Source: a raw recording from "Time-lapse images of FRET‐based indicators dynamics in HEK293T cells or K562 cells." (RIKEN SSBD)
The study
Clustered protocadherins are cell-surface adhesion proteins involved in neuronal self-recognition. FRET indicators of their binding between cells are tested, comparing original with optimized linkers and matched with mismatched protocadherin pairs.

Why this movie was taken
It is one of several one-minute recordings of single donor-acceptor contacts, here with non-identical partners. Two live HEK293T populations were mixed and imaged 24 h later: one expresses a γB2γA3 chimera (mouse γB2 with EC2-EC3 from γA3) with the donor mTurquoise2 in EC1, the other γB2 with the acceptor Venus in EC5. Both lack the intracellular domain and have optimized linkers. Top panel, cyan: donor (405 nm excitation). Bottom, yellow: Venus excited directly at 515 nm, not a FRET channel. Both show the same 27.6 x 7.2 µm field in one confocal plane; 60 frames, about 1.04 s apart, 0 to 61.2 s. Between frames 10 (9.4 s) and 11 (10.5 s), a 515 nm pulse was aimed at an undrawn 2.8 µm circle about 22% from the left and 60% from the top of each panel, to bleach Venus. Donor brightening there would indicate FRET. Images are lightly smoothed and enlarged, with fixed contrast per channel and no drift or fading correction.

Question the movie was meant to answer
Does donor signal in the targeted spot change after the pulse, compared with before it and with the rest of the contact?

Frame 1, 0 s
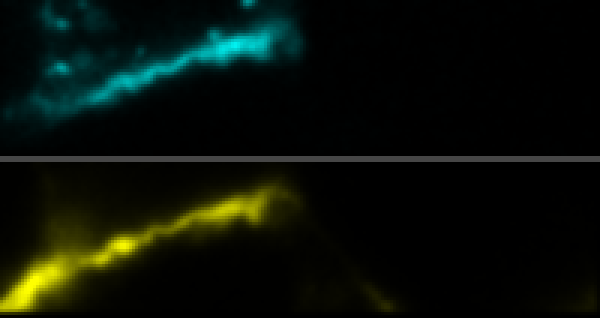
Two HEK293T cells meet here, and their shared border serves as a test of protocadherin recognition. In other work, clustered protocadherins on opposing membranes bind antiparallel, EC1 against EC4 and EC2 against EC3. Such binding would bring the donor on EC1 of one molecule close to Venus on EC5 of its partner, so that Venus drains donor energy. In this pair EC1 and EC4 match, but the chimera's γA3 EC2-EC3 face γB2's own, which should weaken or prevent binding. Bleaching Venus tests this: donors engaged in FRET would brighten, while unpaired donors would not.

Before the pulse, both proteins line the same contact. The donor cell probably lies above it, since its puncta, likely secretory or endocytic vesicles, sit on that side. The Venus cell lies below, its membrane continuing past the contact as a faint edge descending on the right. Venus is brighter at the contact than on that edge, which may mean enrichment, but folded or tilted membrane could look similar. The strong Venus beyond the contact's left end has little donor, so Venus can be bright without this partner. A Venus-rich patch lies within the target area. Overlap at this resolution shows apposed membranes, not molecular binding.

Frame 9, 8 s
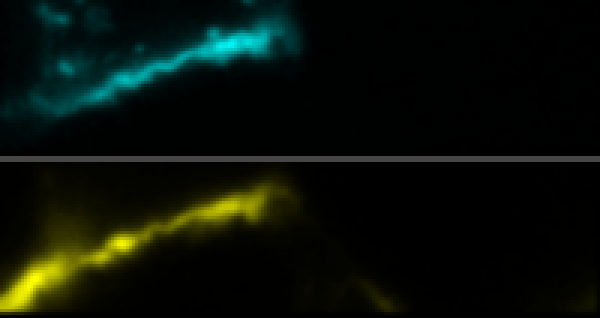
The contact is nearly at rest before the pulse. Both proteins keep the same pattern along the border for these 8 s: the donor stays densest toward the contact's free right end, and the Venus-rich patch in the target area persists at nearly constant brightness. The two membranes do creep together toward the donor cell, by about 0.1 µm, carrying the patch with them. A patch that persists this long suggests a slowly changing structure, such as a membrane fold or a protein cluster. It does not show that individual molecules are still, because exchange within a steady pattern would be invisible here until bleaching marks some of them.

The donor cell's interior is somewhat livelier. Its larger punctum near the left of the contact shifts by about 0.2 µm and changes shape, as expected for a vesicle jostling or being carried in the cytoplasm, though some may be moving through the focal plane. The donor along the membrane in the target area varies by only about 1% between frames, giving a steady baseline for judging any brightening after the pulse.

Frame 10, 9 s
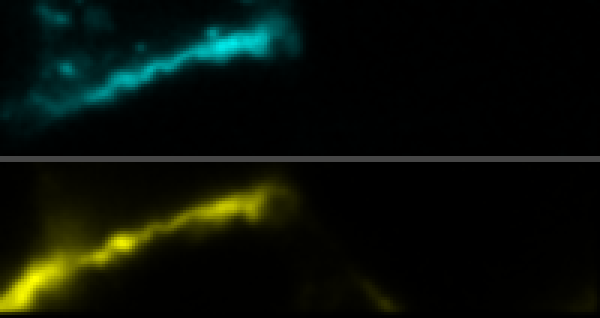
The contact did not visibly change in this last second before the pulse. Both proteins keep their distribution along the border, the Venus-rich patch stays in the target area, and the donor cell's puncta hardly move. The donor's dense stretch near the free end looks slightly dimmer, but by no more than the flicker between neighbouring frames, so it does not indicate protein leaving the membrane.

The two membranes are therefore not remodelling appreciably on a one-second scale, which makes this frame a good reference for the next. A sharp drop in Venus confined to the target could be assigned to bleaching rather than to the contact sliding or folding. The steady donor level does not yet say whether the chimera binds γB2: a constant fraction of donors quenched by bound partners would look just as steady as donors with no partner at all.

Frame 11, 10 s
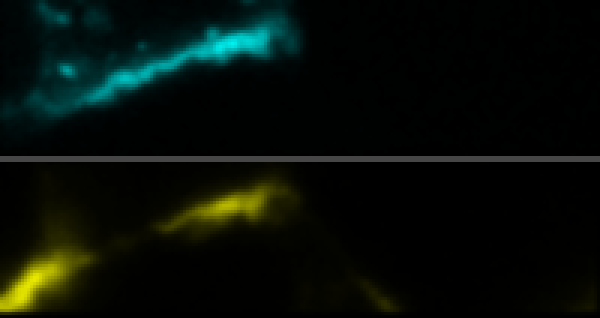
The pulse has destroyed about 90% of the Venus fluorescence on γB2 in the targeted stretch, including the bright patch, leaving only a faint trace. The dark gap spans roughly 3 µm of the contact, as expected from the 2.8 µm target, while Venus persists on both sides, though its near flanks are partly bleached too. The donor still runs unbroken through the gap, so the membranes have not separated there. The γB2 molecules are probably still in place but dark, and little unbleached γB2 has yet moved in from the flanks.

Donors that had been losing energy to Venus should now be brighter, and the chimera's donor in the gap does step up, by about 7% in this one frame, against about 1% of ordinary flicker. The dense stretch near the free end, outside the target, gains only about 2%. A small fraction of donors may therefore have been in FRET. In matched γB2 contacts filmed the same way the step is about 35–45%, so recognition here is at most weak. Even the 7% is not proof of binding: in other work, light at the acceptor's wavelength alone brightened CFP by 5–15% without any acceptor (PMC3072413), though mTurquoise2 was not tested.

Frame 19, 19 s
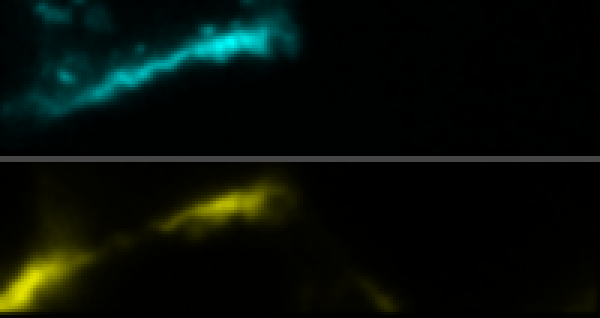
The γB2 molecules are refilling the bleached stretch only slowly. Nine seconds after the pulse the gap's Venus has risen only from about 9% to 11% of its earlier level, seen as a slightly clearer thread and spot. A freely diffusing membrane protein would be expected to fill much of a 3 µm gap in this time, so γB2 is probably hindered. With no intracellular domain, direct cytoplasmic anchoring is unlikely. Cis clustering, crowding, folded membrane or binding across the contact could each slow it, so slow return alone does not show recognition of the chimera.

The donor in the gap holds its small step, still about 6–7% above its level before the pulse. With acceptors mostly dark, that is what a small fraction of released donors would do, though light-induced brightening of the donor itself could persist too. The contact is also remodelling. It creeps about 0.1 µm farther toward the donor cell, the small γB2 hook near the free end shortens, and the inner end of the dense stretch brightens in both proteins, as folding or tilting membrane would do without any FRET. Meanwhile, the donor cell's bright punctum dims and shifts about 0.3 µm toward the contact, consistent with vesicle movement or drift out of focus.

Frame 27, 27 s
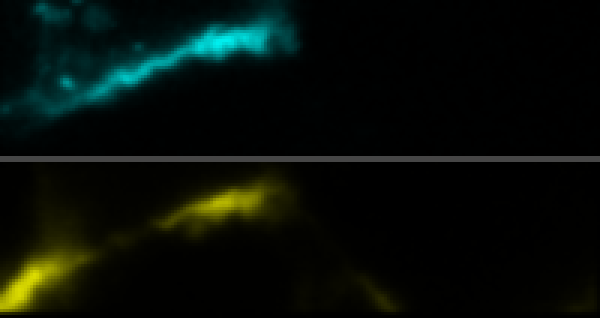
The bleached stretch of γB2 has still hardly refilled. Seventeen seconds after the pulse its Venus stays near 11% of the starting level, after a small early gain that has levelled off, and its edges have not visibly closed in. Most γB2 here therefore exchanges little with the flanks over this time, which strengthens the case for hindered movement, though not for any one cause. Matched γB2 contacts filmed the same way refill just as little, so the slowness is not a sign of this pair's binding or lack of it.

The chimera's donor in the gap remains about 6% above its level before the pulse, so the small step has lasted without growing. This still fits weak FRET at most. Outside the target, the inner end of the dense stretch brightens further in both proteins as the contact creeps another 0.1 µm toward the donor cell, and the γB2 hook merges into the free end. Gain in both channels points to membrane folding, tilting or gathering there, because donor release would not raise Venus.

The donor cell's bright punctum wavers, then ends about 0.3 µm nearer the contact, as a jostled vesicle might; the frames show no fusion with the membrane.

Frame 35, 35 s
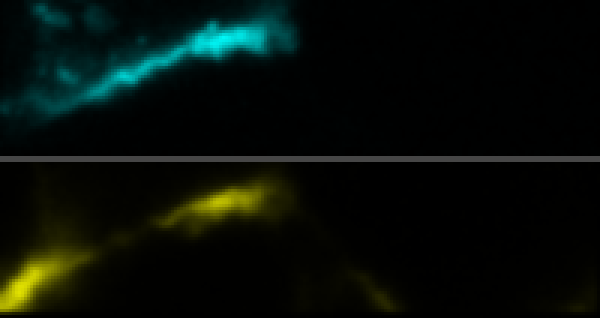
The bleached stretch of γB2 remains almost unfilled 25 s after the pulse. The same faint Venus thread and spot cross it, and unbleached γB2 does not advance into it. Most γB2 there is still exchanging very little with its neighbours, although slow return alone cannot distinguish binding across the contact from cis clustering, crowding or folded membrane.

The chimera's donor stays continuous through the gap and keeps its small gain of about 6–7% over the level before the pulse. The acceptors are still mostly dark, so the result still points to weak FRET at most, or to light-induced brightening of the donor, in this mismatched pair. The flanking membrane keeps remodelling: the inner end of the dense stretch is now about a third brighter in donor than before the pulse and has also gained Venus, and a small γB2 bulge grows on the Venus cell's side beneath it. The contact has crept a little farther toward the donor cell.

The donor cell's punctum dims, stretches and ends about 0.3 µm farther from the contact, reversing its earlier approach. That back-and-forth suggests a vesicle jostling or tilting through the focal plane rather than steady delivery to the membrane.

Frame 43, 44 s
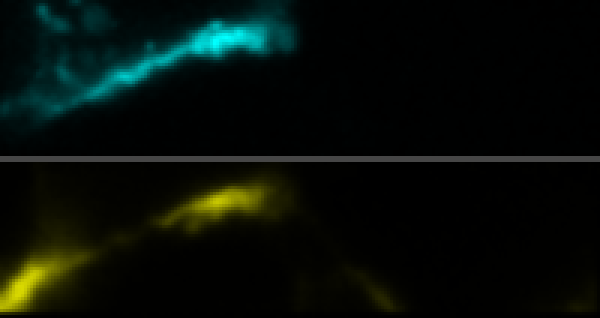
The clearest activity is now in the donor cell's cytoplasm. A small, faint chimera-bearing punctum sits nearly still above the contact until about 40 s, then between one frame and the next, at about 41 s, shifts roughly 0.7 µm to lie against it, between the bleached stretch and the dense donor region. A wait followed by a quick step would fit a vesicle carried along the cytoskeleton, but a diffusive jump, or a second vesicle entering focus as the first leaves, could look the same. It stays distinct at 44 s, so no fusion is seen. The larger puncta near the left end only stretch and bend.

At the contact, γB2 in the bleached stretch has not recovered beyond about 11% of its starting level 34 s after the pulse, so hindered exchange persists. The chimera's donor there is starting to lose its small gain, and now stands about 4–5% above its level before the pulse. Venus has not returned, so renewed quenching is not the reason; slight donor fading, sideways movement or a small focus change is likelier. The arriving punctum lies at the edge of the bleached stretch, so any local donor gain beside it would reflect membrane traffic rather than released donor.

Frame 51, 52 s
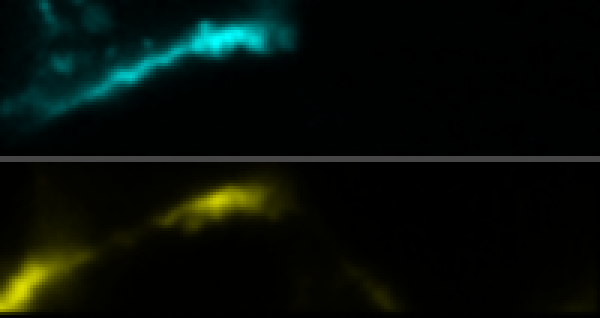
The small chimera-bearing punctum that reached the contact now lingers there. It stays distinct for the whole 8 s, shifting by no more than about 0.2 µm, with no flash or spreading of donor into the membrane. A tethered or trapped vesicle would behave this way, but so would one simply held up in crowded cytoplasm. A second faint punctum becomes visible nearby from about 47 s, probably by entering the focal plane, so focus could also explain part of the earlier arrival. The larger punctum near the contact's left end changes from a curved streak to a compact spot, as a tubule or vesicle might when it rounds up or tilts.

At the contact, γB2 in the bleached stretch remains mostly dark 42 s after the pulse, so exchange with the flanks is still strongly limited. The chimera's donor there keeps drifting down, to about 3–4% above its level before the pulse, while the dense stretch outside the target stays bright. The small γB2 bulge on the Venus cell's side continues to fill, so the contact's membranes are still changing shape.

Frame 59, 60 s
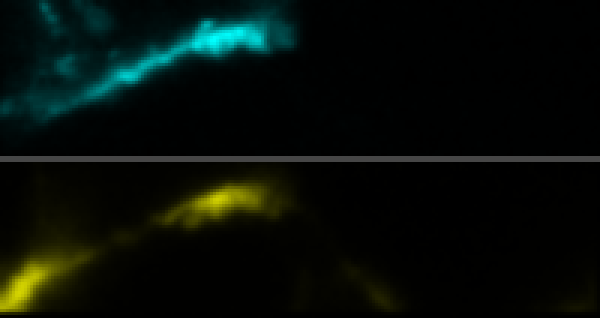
The small chimera-bearing punctum beside the contact stops being separate from it. It is distinct until about 53 s, then from 55 s leaves only a faint shoulder on the membrane's cytoplasmic side. Docking or fusion is possible, but no donor flash or spread accompanies the change, so a small shift toward the membrane or out of focus explains it equally well. The second faint punctum remains nearby, and the larger one only changes shape.

At the contact, γB2 in the bleached stretch is still mostly dark 50 s after the pulse, so slow exchange has lasted through the recording. The chimera's donor there is now only about 2% above its level before the pulse, having lost most of its early 7% step without any return of Venus. Slow donor fading, sideways movement or refocusing of the membrane can account for that loss. The early step, far smaller than the 35–45% of matched γB2 contacts filmed the same way, therefore remains the only sign of FRET, consistent with weak or absent EC2-EC3 recognition. A small bound fraction remains possible.

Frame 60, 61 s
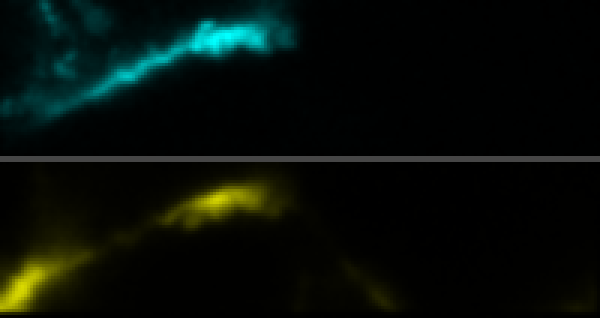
The contact does not visibly change in this last second. γB2 in the bleached stretch is still mostly dark 51 s after the pulse, crossed only by its faint Venus thread. The chimera's donor there stays within its usual flicker between these two frames, close to its level before the pulse, and its brightest knot looks slightly narrower. The movie therefore ends with the small donor gain that followed the pulse largely gone, although the acceptors have not returned. That fits weak or absent recognition between mismatched EC2-EC3 domains, but does not exclude a small bound fraction.

Only the donor cell's puncta change. The larger one opens from a compact spot into a hook, as a bending tubule or neighbouring vesicles might, and the second faint punctum near the contact fades to a smear, probably by moving slightly out of focus. The shoulder left by the earlier punctum persists on the membrane, so its fusion remains unproven.

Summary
Two HEK293T cells share a contact, with the γB2γA3 chimera carrying the donor on one membrane and γB2 carrying Venus on the other. Close binding between them would let Venus quench the donor, so bleaching Venus should brighten bound donors. In this pair the EC2-EC3 domains do not match, which should weaken binding.

From 0 to 9.4 s both proteins held a nearly steady pattern, with a Venus-rich patch inside the target. By 10.5 s the pulse had removed about 90% of Venus over roughly 3 µm of γB2, while the chimera stayed continuous there, so the contact had not come apart. The donor there stepped up by about 7%, held this for some 25 s, then drifted back to within about 2% of its starting level. The gap's Venus rose only from about 9% to 11% and then stopped, so γB2 exchanged slowly with its flanks. Meanwhile the contact crept toward the donor cell and the inner end of its dense stretch brightened. The donor cell's puncta moved and changed shape. One stepped against the contact at about 41 s and became a faint shoulder from 55 s, with no demonstrated fusion.

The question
Yes, but only slightly. Followed along the moving membrane, the targeted donor rises about 7% across the pulse (9.4 to 10.5 s), twice the largest other frame-to-frame change, while the dense stretch outside the target gains about 2%. The gain falls away after about 35 s although Venus stays dark, so renewed quenching did not cause the loss. Filmed the same way, two matched γB2 contacts rise about 35–45% and a matched chimera contact about 20%, so the test can see binding; two other mismatched contacts with this pair rise about 2% and 5–7%. The mismatched pair therefore shows weak FRET at most. The 7% may be a small bound fraction, or no binding at all: in other work, light at the acceptor's wavelength brightened CFP by 5–15% with no acceptor present (PMC3072413). A donor-only contact given the same pulse would separate these. Bound partners whose fluorophores lie too far apart would also be missed.

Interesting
1. γB2 barely refills the gap in 51 s, despite lacking its intracellular domain. Matched contacts refill just as little, so slow exchange is not a readout of recognition. Cis clustering, crowding, folds or trapping in the membrane may hinder it; in other work about a third of a cadherin stripped of its EC1 and tail was still immobile at junctions (PMC4728362). The slow return is clear, its cause is not. Bleaching γB2 on non-contact membrane, and cis-interaction mutants, would separate these.

2. The donor cell has bright puncta, but the Venus cell shows no comparable ones in this field. Other cells expressing γB2-Venus do show bright internal bodies, so the construct can reach such compartments and stay visible there. The contrast here more likely reflects how little of the Venus cell's interior is in view, or differences between cells, than Venus being hidden by acid. Z-stacks with endosome or lysosome markers would test it.

3. The contact moves about 0.3–0.5 µm toward the donor cell over the minute, most of it by 35 s, while the Venus cell's free edge hardly shifts, so stage drift is unlikely. The inner end of the dense stretch gains about 40% in donor, and about 30% in Venus since the pulse, the γB2 hook disappears and a bulge grows on the Venus cell's side. Gain in both proteins suggests membrane folding, tilting or gathering rather than FRET. I am confident of the change, less so of the cause; focus could contribute. A membrane dye, z-stacks and actin inhibition would help.

